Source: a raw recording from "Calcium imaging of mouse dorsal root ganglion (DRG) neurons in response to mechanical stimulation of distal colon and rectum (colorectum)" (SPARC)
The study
Mouse colorectum, spinal nerves and T12 to S1 DRGs are kept connected ex vivo in warm Krebs solution. Mechanical stimuli (distension, mucosal shear), then chemicals, are applied to the colorectum to characterise its sensory neurons and locate them among the ganglia.

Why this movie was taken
It is one of many recordings, covering different ganglia, stimuli, and animals of zymosan and saline groups. It shows the T12 ganglion of a female, 19.7 weeks, zymosan group (treatment not detailed). VGLUT2 sensory neurons express GCaMP6f (brighter when calcium rises); only a small share of a ganglion's neurons serve the colon. The stimulus, inferred from the file name, is probably graded distension (15 to 60 mmHg); onset times are not recorded. Top: widefield fluorescence, reduced. Bottom: same field, aligned, each spot's rise over baseline relative to its surroundings (black none, white 4%), lightly smoothed; field-wide changes are hidden, and focus shifts, movement or debris can also light it up. Rings or crescents there during shifts are probably dust. 175 frames, 0 to 34.8 s, one in 12 kept, so brief events may be missed; the record's frame rate does not fit this file. Scale unknown.

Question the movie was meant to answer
Does calcium change in any neurons of this ganglion during the recording, and if so, which ones, when and for how long?

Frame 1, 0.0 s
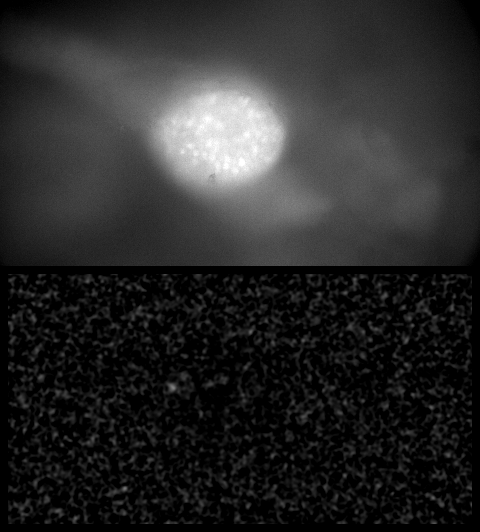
The T12 ganglion is close to rest, with its sensory neurons holding calcium low and only one weak candidate for local activity. The oval ganglion holds tightly packed neuron cell bodies, seen as many small bright spots because resting GCaMP6f already glows. Their brightness reflects expression level and focus as much as activity. The dimmer bands leaving opposite ends are probably the spinal nerve and dorsal root, which carry each neuron's peripheral and central axon branches.

In colonic afferents, stretch opens mechanosensitive channels at endings in the gut wall, and spikes travel up the nerve and can invade the soma. There, voltage-gated calcium channels open and GCaMP6f brightens quickly, then fades over about a second or longer as calcium is cleared. Probable graded distension should therefore pick out a few scattered cells, since most T12 neurons serve other tissues. Zymosan inflames the colon in other studies and can sensitise such afferents, but one recording cannot test that.

In the rise map, most of the ganglion matches the noise outside it. One faint, compact spot sits just inside its margin near one nerve stump, with weaker patches beside it. It could be a neuron with slightly raised calcium, or a small shift at the bright edge; its time course should help decide.

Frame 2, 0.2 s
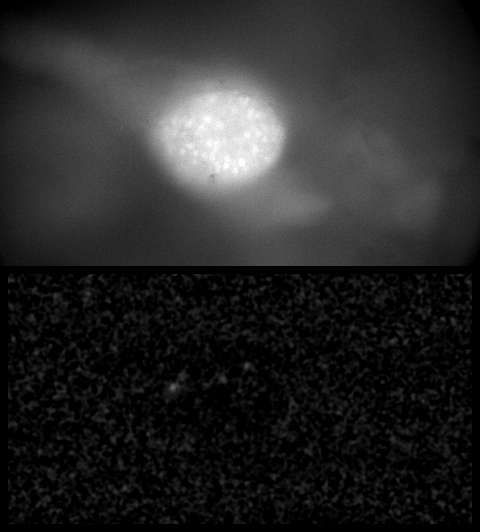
The ganglion stays essentially at rest, and the candidate near the nerve stump remains possible but unproven. It keeps the same place while the surrounding noise falls, and a soma that had fired shortly before would still hold calcium above baseline, since GCaMP6f fades more slowly than this 0.2 s step. However, the map is smoothed in time, so neighbouring frames share data and persistence across one step adds little. A small shift lasting across both frames would also look the same.

Two fainter compact spots also stand out, one inside the ganglion where a weak patch was already present and one newly distinct near its margin farther along the same side. Both are well below the 4% ceiling and close to flicker, so they remain tentative. All three lie along one side of the ganglion, which could mean a few weakly active neurons or a slight tilt or focus change there. No other neurons show a clear rise, and nothing indicates that distension has begun.

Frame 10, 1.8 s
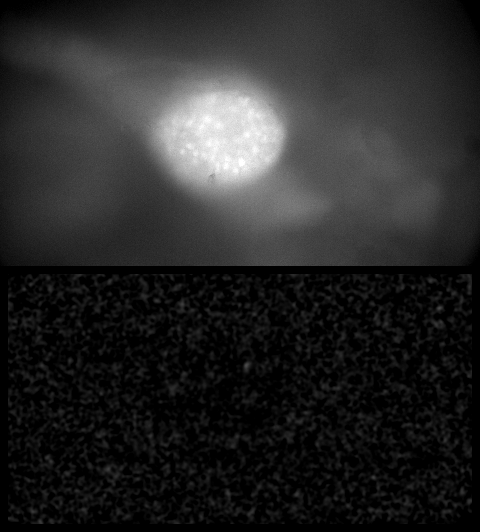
The neuron candidate near the nerve stump returns almost to baseline. It stays clearly raised until about 1.2 s, weakens by 1.6 s and is barely above noise at 1.8 s. If it is a soma, calcium entry has probably stopped, and pumps, exchangers and mitochondria are clearing the ion while GCaMP6f releases it. Holding before falling fits a few late spikes better than smooth decay from a single earlier burst, but at this low amplitude the shape is uncertain, and tissue settling after a small shift could look the same.

The weak interior spot is lost by about 1.2 s, whereas the spot near the margin farther along persists at 1.8 s, slightly elongated. Another faint spot beside it shows only around 0.8 to 1.0 s. These different time courses argue somewhat against one uniform tilt, though uneven movement remains possible. No new neurons are recruited, so nothing yet suggests a response to distension.

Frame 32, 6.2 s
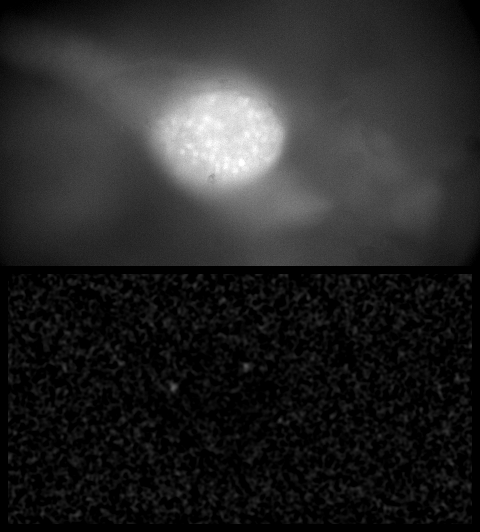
The candidate neuron near the nerve stump raises its calcium in weak, repeated bouts, as expected if a few spikes reach its soma now and then. A broad, faint rise at 2.6 s becomes a compact spot near 3.4 s, sinks by 4.2 s, then returns to a similar strength at 5.4 s and again at 6.2 s. The fluctuations stay at one place and exceed those along most of the margin, which suggests intermittent low-rate firing. Rocking of the tissue in flowing solution could still mimic them, and the ganglion does slide slightly sideways between about 5.4 and 6.2 s.

The spot near the margin farther along stays weakly raised through most of this period. GCaMP6f should largely fade in that time, so a neuron here would need continued calcium entry, probably from slow ongoing firing; a lasting focus offset fits too. It is not fully independent, because both spots dip near 4.2 s and strengthen together at 6.2 s, so some shared movement remains likely. No other neuron clearly joins, so this looks more like background activity than a distension response.

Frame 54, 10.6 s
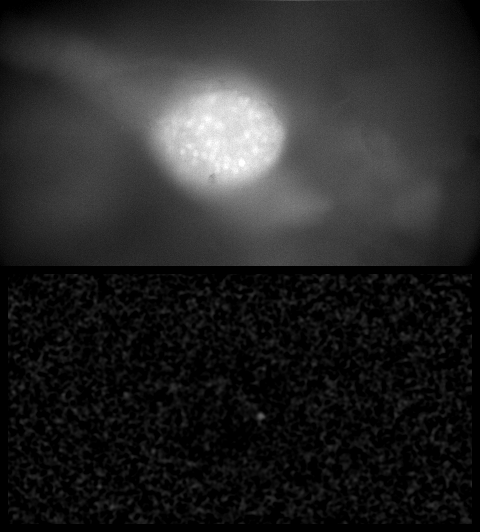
A different sensory neuron probably becomes active, on the side of the ganglion toward the opposite nerve stump, and gives three brief calcium transients. A compact, soma-sized rise appears there at 7.0 s and is nearly gone by 7.6 s, returns weakly at 9.6 s, sinks by 10.0 s, then comes back clearest at 10.4 to 10.6 s. All three sit at one place, as expected if single spikes or short volleys briefly open calcium channels and the ion is cleared in between. In DRG somata GCaMP6f usually returns to baseline in 1 to 2 s (PMC6513768); these rises are weak enough to sink into noise earlier.

The earlier candidates quieten. The first stump candidate fades, reappears weakly near 8.2 s and again near 10.2 s; the margin spot dwindles and is lost by about 9.5 s. Its steady firing or focus offset therefore did not last.

The new site lies away from the other three, weakening the idea of a tilt confined to one side. A small sideways shift near 10.2 s could touch the last rise but not the first two. One cell flickering while others fall looks like scattered, unsynchronised firing; without an onset time, this does not establish a response to distension.

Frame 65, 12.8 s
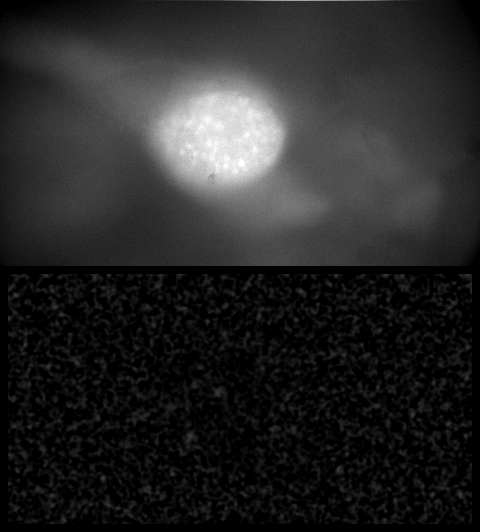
The neuron toward the opposite nerve stump ends its third brief transient. Its compact rise is already weaker at 10.8 s and is near noise by 11.0 to 11.2 s, a stepwise fall rather than a sudden loss. A soma whose calcium entry stopped should fade like this as pumps and exchangers clear the ion and GCaMP6f releases it, with a rise this weak reaching noise early. Because all three transients have come from one soma-sized place and ended alike, a neuron firing now and then is a better reading than passing debris, although a slight shift just before the last rise leaves some doubt.

The ganglion then stays near rest until about 12.0 s, without the lingering calcium expected from sustained firing. By 12.4 s two faint patches appear, one deep inside the ganglion and one nearer its margin. They are close to flicker, and the deeper one does not hold its place between 12.4 and 12.8 s. The ganglion also slides slightly sideways at this time, so movement is more likely than two neurons receiving a few spikes. Two weak patches, with no stimulus time, do not establish recruitment by distension.

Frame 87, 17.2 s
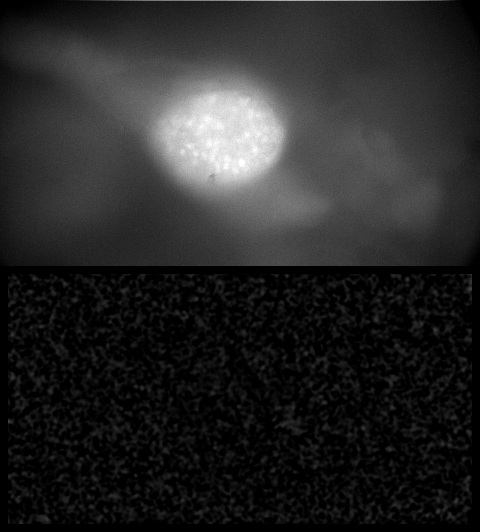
One neuron, the cell that flickered at 7.0, 9.6 and 10.6 s, probably fires again briefly; the rest of the T12 ganglion stays at rest. At 15.4 to 15.8 s a faint, soma-sized spot shows inside the ganglion toward the shorter nerve stump and is gone by 16.4 s. It lies at the same place as the earlier brief rises, which flicker would not be expected to choose repeatedly, so a spike or short volley is now the likeliest cause. The returns are seconds apart and irregular, more like ongoing low-rate firing than a held response to stretch.

The two weak patches seen at 12.8 s are both lost by 13.6 s. Appearing and disappearing together at such low amplitude favours a brief shift over two neurons firing.

At 17.2 s a broader, streaky patch lies at or just beyond the ganglion's edge, near where one nerve leaves. Its shape and place do not suit a cell body, and the ganglion has just slid slightly sideways, so movement or passing debris is more likely. Nothing here suggests recruitment by distension.

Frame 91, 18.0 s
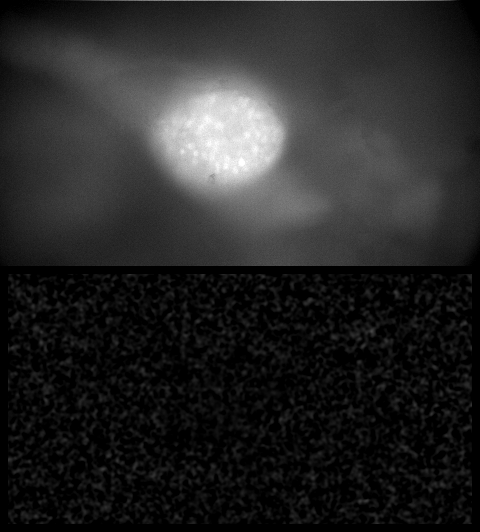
The T12 neurons remain at rest, with no soma raising its calcium above flicker between 17.2 and 18.0 s. The streaky patch by the nerve exit is only a trace at 17.4 s and gone by 17.6 s; such a quick loss, at a place without evident cell bodies, further favours slight movement or passing debris over axonal calcium. Another faint, diffuse patch at 18.0 s lies well outside the ganglion, so it is not a responding sensory neuron.

The quiet is fairly informative, because the bright ganglion flickers less in the rise map than the dim tissue around it, and a soma firing a strong burst in focus should stand out and linger. A spike or two, or firing in deeper cells diluted by out-of-focus glow, could still be missed. Either distension is not under way or it is not strongly driving the neurons in view; without an onset time, these cannot be separated.

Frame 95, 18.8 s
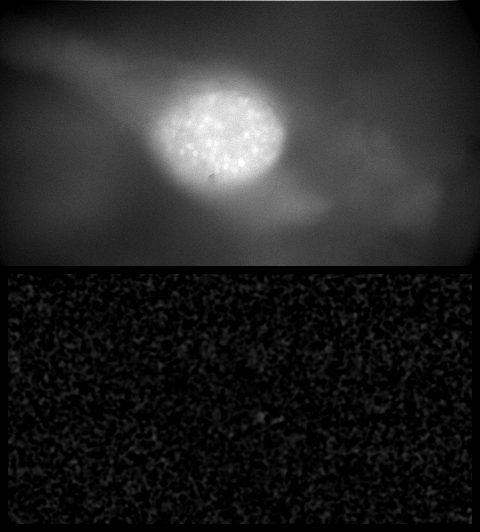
The recurrent neuron toward the shorter nerve stump probably begins another brief calcium rise, while a separate signal at the margin beside it looks like displacement. The inner, rounder patch appears at 18.8 s at the place where this cell flickered at 7.0, 9.6, 10.6 and 15.6 s, so a further spike or short volley is the simplest reading even though only one frame here shows it clearly.

The marginal signal is absent at 18.0 s, present at 18.2 s and holds its place through 18.6 s as a small spot with a tail, then becomes weaker and more drawn out. It lies at the steep brightness edge, and the ganglion slides slightly sideways over just these frames, so a moved edge or debris suits it better than a soma. The fainter spot in tissue outside the ganglion at 18.2 to 18.4 s fits the same movement.

A trace also appears by 18.8 s at another soma inside the opposite part of the margin, still too weak to judge. Recruitment by distension remains unsupported.

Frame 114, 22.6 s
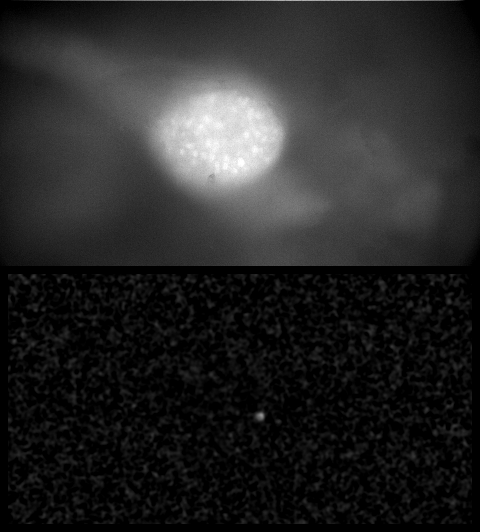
Two sensory neurons take in calcium on separate time courses, the most convincing activity so far. The first soma, inside the ganglion near its margin, starts to rise at about 18.8 to 19.0 s, is clearly raised by 19.4 s, peaks near 20.4 s, then fades from 21.0 s to a trace by 22.6 s. A rise of over a second and a slower fall fit a burst of spikes opening voltage-gated calcium channels, then clearance of the ion and its release from GCaMP6f.

The second is the recurrent cell beside the shorter nerve stump. The rise that began at 18.8 s peaks at 19.0 s and is gone by 19.6 s, a weak one follows near 21.2 s, and a stronger one jumps up at 22.0 s and is brightest at 22.6 s. It occupies the same place as the rises at 7.0, 9.6, 10.6 and 15.6 s, so one neuron firing repeatedly now seems clear.

Compact rises with separate time courses and quiet neighbours argue against shared movement. Different distension thresholds could stagger the cells, but the recurrent cell's irregular repeats look more like ongoing firing.

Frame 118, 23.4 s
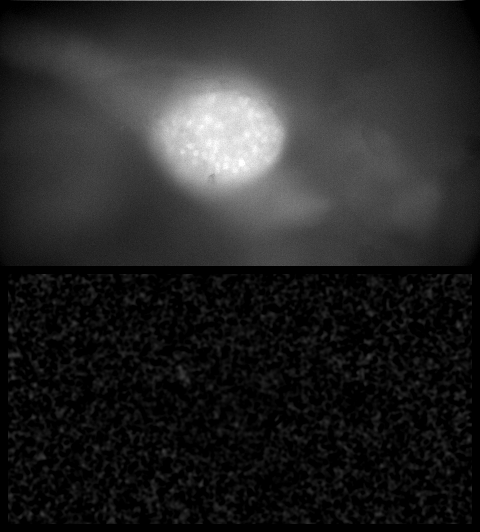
The recurrent neuron beside the shorter nerve stump stops taking in calcium and returns to baseline. Its compact, soma-sized signal holds at 22.8 s, drops clearly by 23.0 s, is a trace at 23.2 s and is near noise by 23.4 s. A steep rise at 22.0 s, a plateau of about 0.8 s and then this fall fit several spikes arriving close together and ceasing, leaving pumps, exchangers and mitochondria to clear the ion.

The fall is quicker than the first soma's fade, but this cell's earlier transients also ended within about half a second. The ganglion slides sideways at about 23.2 s and fine streaks appear at the nearby margin; the fall had already begun, so movement can only have hastened its end.

A faint, drawn-out patch just inside the opposite margin, near the longer nerve, lasts from 22.8 to 23.4 s but changes shape. It lies about two soma widths from the candidate seen at the start, so it is a different site. Movement is at least as likely there as a weakly active neuron. No neuron holds a clear rise now, and sustained recruitment by distension remains unsupported.

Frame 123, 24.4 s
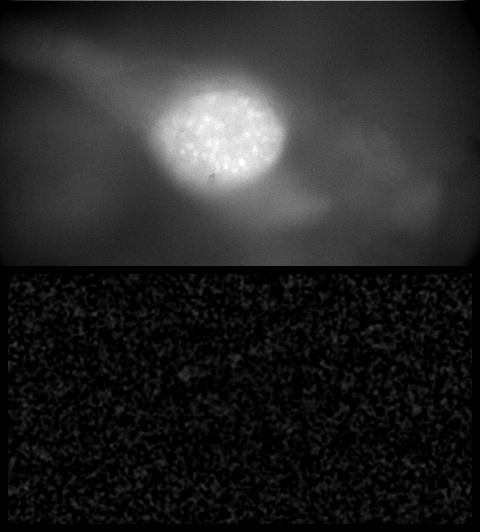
A sensory neuron just inside the ganglion margin, near the longer nerve, now looks likelier to be holding raised calcium. Its faint, drawn-out signal becomes more compact at 23.6 s, strengthens at 23.8 s with a short extension toward the ganglion interior, then weakens but remains a rounded, roughly soma-sized patch at 24.4 s. I gave movement at least equal weight before; about 1.6 s at nearly one place now tips slightly toward a cell. A few spikes spread over this time could keep calcium entry near balance with clearance, whereas one brief burst would probably have left a steadier decline.

A fainter spot appears at 24.0 s along the ganglion's adjacent margin and holds its place to 24.4 s. It could be a second weakly active neuron, but both sites lie on the same side, where a slight tilt could raise them together. The neuron beside the shorter nerve stump stays at rest. Two weak signals without a known stimulus time do not show recruitment by distension.

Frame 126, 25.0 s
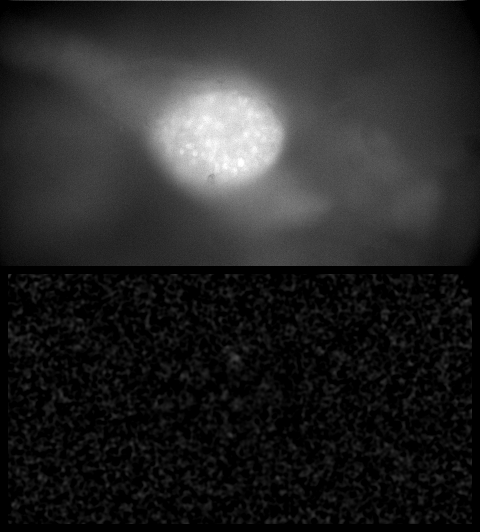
A second sensory neuron at the ganglion margin may now be building up calcium while the cell near the longer nerve weakens. The margin spot first seen at 24.0 s becomes clearer at 24.6 s, stays compact at 24.8 s and is slightly broader at 25.0 s. A climb of about a second at nearly one place fits repeated spikes letting calcium in faster than pumps and exchangers remove it. Meanwhile the signal near the longer nerve thins at 24.6 s and is only a faint patch by 24.8 to 25.0 s, as expected once firing stops.

These opposite courses weaken the shared tilt I raised earlier. However, the ganglion jumps sideways between 24.6 and 25.0 s, the largest movement so far though still a small fraction of a soma, so displacement may account for the late broadening at this steep brightness edge. The climb itself began before the jump. A faint trace also returns by 25.0 s at the interior soma that was active around 20 s, too weak to count yet. One small rise replacing another still does not show recruitment by distension.

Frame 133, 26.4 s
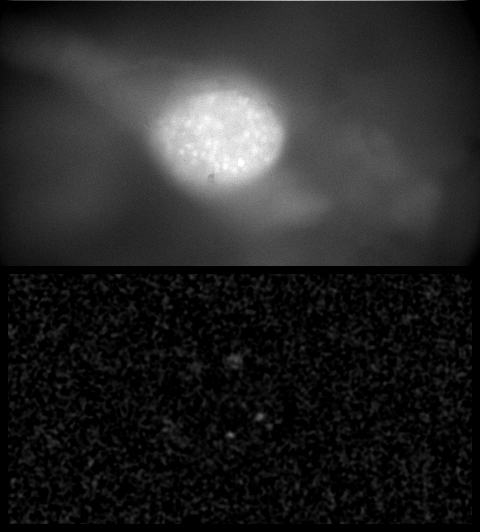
Two sensory neurons that were active around 19 to 23 s probably take in calcium again while the margin candidate stays raised, so three signals overlap clearly for the first time. The margin signal persists throughout but broadens. The interior soma last raised around 20 s climbs from a trace at 25.0 s to a compact spot by 25.6 s and is strongest near 26.2 to 26.4 s, as expected if repeated spikes keep voltage-gated calcium entry ahead of clearance. The recurrent cell toward the shorter nerve stump joins at 26.2 s and is bright by 26.4 s, with a fainter neighbour that could be another cell or a displaced edge.

Both return at the same places as before, which supports two real neurons rather than chance flicker. Their different onsets argue against one shared movement, and neither coincides with the sideways jump at 25.0 s, although diffuse patches along the remaining margin still suggest some movement.

Afferents recruited as the colon stretches could overlap like this. So could ongoing firing, which the recurrent cell already showed when the ganglion was otherwise quiet. Without an onset time, distension remains unproven.

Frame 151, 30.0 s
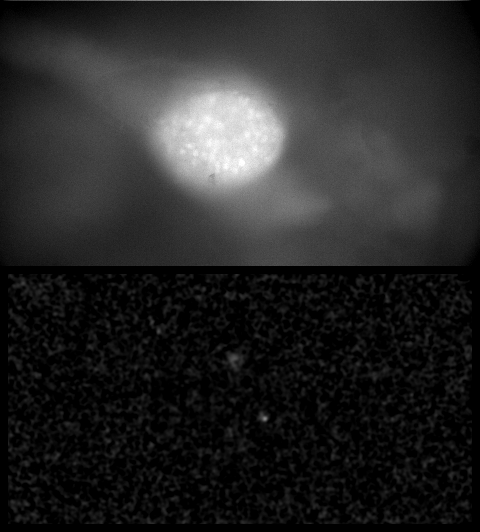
A sensory neuron toward the shorter nerve stump probably fires the clearest burst so far. Nothing distinct stands there at 27.0 s; a trace by 27.6 s grows into a compact rise at 28.2 s, peaks near 29.0 s and is weaker, with a faint halo, by 30.0 s. A climb of about a second and a half and a slower fall fit several spikes opening voltage-gated calcium channels, then gradual clearance. It sits about two-thirds of a typical soma's width from the recurrent cell's signal at 26.4 s, more than the small tissue shift can explain, and it rises and fades more slowly, so a close neighbour is likelier than the same cell.

The two rises seen at 26.4 s end differently. The recurrent cell is near noise by 27.0 s, as after its earlier brief transients, whereas the interior soma fades over more than a second, until about 27.8 s. Separate decays favour neurons over one movement.

The margin signal persists throughout, broad and diffuse. Sustained firing in a deeper, out-of-focus neuron could explain this, as could a lasting focus change. Colonic distension could drive the burst, but one clear cell does not establish it.

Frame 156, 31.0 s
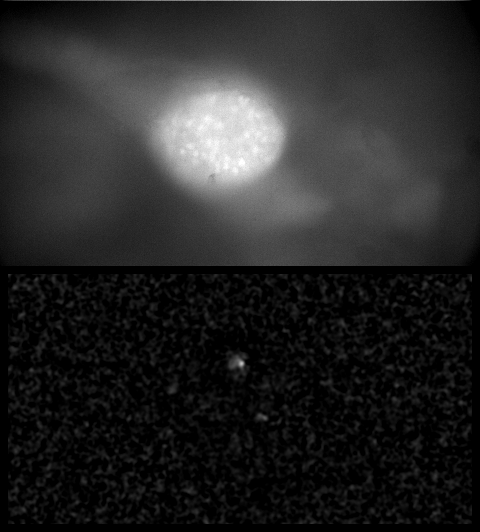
A sensory neuron at the ganglion margin now probably takes in a burst of calcium beside the place where the broad signal has lingered. The patch is diffuse at 30.0 s and begins to strengthen by 30.2 to 30.4 s. A compact core stands out by 30.6 s, about one soma's width from the middle of the broad patch, and is brightest by 31.0 s. The separate position suggests a shallow neuron joining a deeper, blurred source. The cell bodies look no sharper than before, so better focus is a weaker explanation.

The neuron toward the shorter nerve stump recovers slowly and its fade pauses at 30.4 to 30.8 s. At 30.6 to 31.0 s the spot is drawn out into two lobes, one of them at the place of the recurrent cell, so the neighbours are probably raised together for a moment.

A faint spot appears near the longer nerve from 30.4 s. It lies where the first candidate stood at the start of the recording, about two soma widths from the cell suspected at 24.4 s, so the early site rather than that one is returning. Overlapping signals with separate courses make distension more plausible without proving it.

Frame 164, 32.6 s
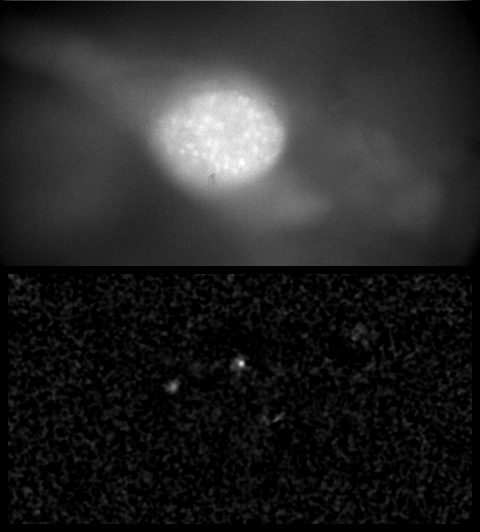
Three sensory neurons now probably take in calcium, each on its own time course. The margin cell appears to fire a second burst: its core stays bright at 31.2 s, dims to a little over half its first peak by 31.8 s, then sharpens again from 32.0 s and is brighter than before at 32.6 s. A pause in spiking would let clearance catch up before calcium channels reopen. The halo is weaker than before, so focus may contribute.

The cell near the longer nerve, at the site first seen at 0.0 s, climbs steadily from about 31.0 s to its clearest signal yet, including while the margin core fades. That strengthens the case for a neuron there and argues against one shared shift.

The recurrent cell toward the shorter nerve stump gives another brief transient at 31.8 to 32.0 s and fades by 32.4 s, while its neighbour's long burst has nearly gone.

From about 32.2 s the whole field dims, more outside the ganglion than within it, and a thin streak at the margin and a patch outside the ganglion appear with it. These two are probably optical or debris, but the margin core brightens in its own right during the dimming. Distension remains plausible, but unproven.

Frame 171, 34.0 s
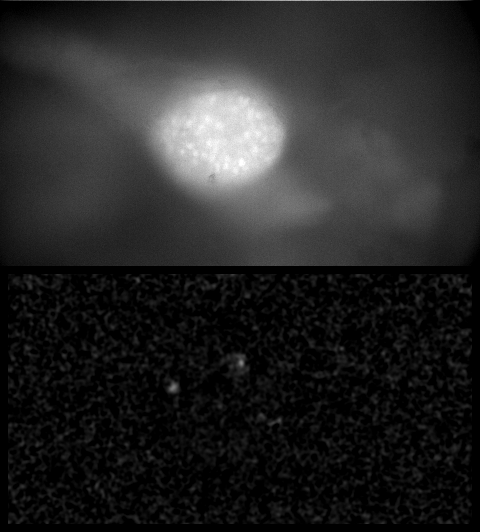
The margin neuron passes the peak of its second burst while the cell near the longer nerve keeps its calcium raised. The margin core is brightest around 33.0 s, then dims to about half by 34.0 s. That course fits spiking that slows or stops, leaving pumps and exchangers to clear the ion. The peak coincides with the lowest point of the field-wide dimming, which reverses from about 33.4 s, so its size is less certain than its first burst. A fainter halo remains to one side of the core, probably a separate source, either a deeper, blurred neuron or a lasting focus offset.

The cell near the longer nerve holds a fairly steady, compact signal throughout. For GCaMP6f, such a plateau suggests continuing spikes that balance clearance, and its independence from the margin core further weakens shared movement.

The recurrent cell toward the shorter nerve stump fires briefly again: its spot returns at 33.6 to 33.8 s in its usual place and is fading by 34.0 s. The adjacent thin streak arose with the dimming and is a separate marginal feature, more like debris or an edge than a soma. Sustained distension could drive the longer-nerve and margin cells, but so could spontaneous firing.

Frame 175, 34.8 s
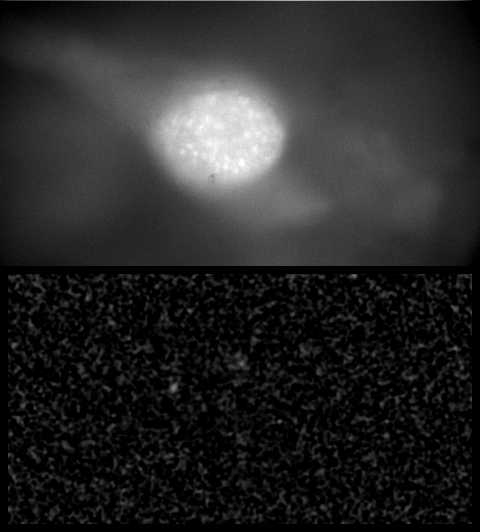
The neuron near the longer nerve still holds raised calcium as the recording ends, while the margin neuron has partly recovered. The first cell's compact signal stays in place through 34.8 s. It has now lasted over 4 s, longer than the 1 to 2 s in which GCaMP6f usually returns to baseline in DRG somata (PMC6513768), so continued spiking is likely, though a lasting local focus offset remains possible. The margin core has dropped to about 40% of its peak by 34.4 s and levels off above its weak halo, as expected once calcium entry slows and clearance dominates.

The recurrent cell toward the shorter nerve stump is back near baseline by 34.2 s. A trace at the interior soma near 34.6 s falls too close to the noisier end of the recording to count, and no further neuron clearly joins. Noise jumps at 34.8 s as it did at 0.0 s, probably from less averaging at the recording's ends.

Overall, a few scattered neurons raised calcium, one of them briefly and repeatedly since 7.0 s and the strongest after about 28 s. The late, longer rises fit sparse colonic afferents responding to distension; the repeated brief ones look more like ongoing firing, and without an onset time neither cause can be fixed.

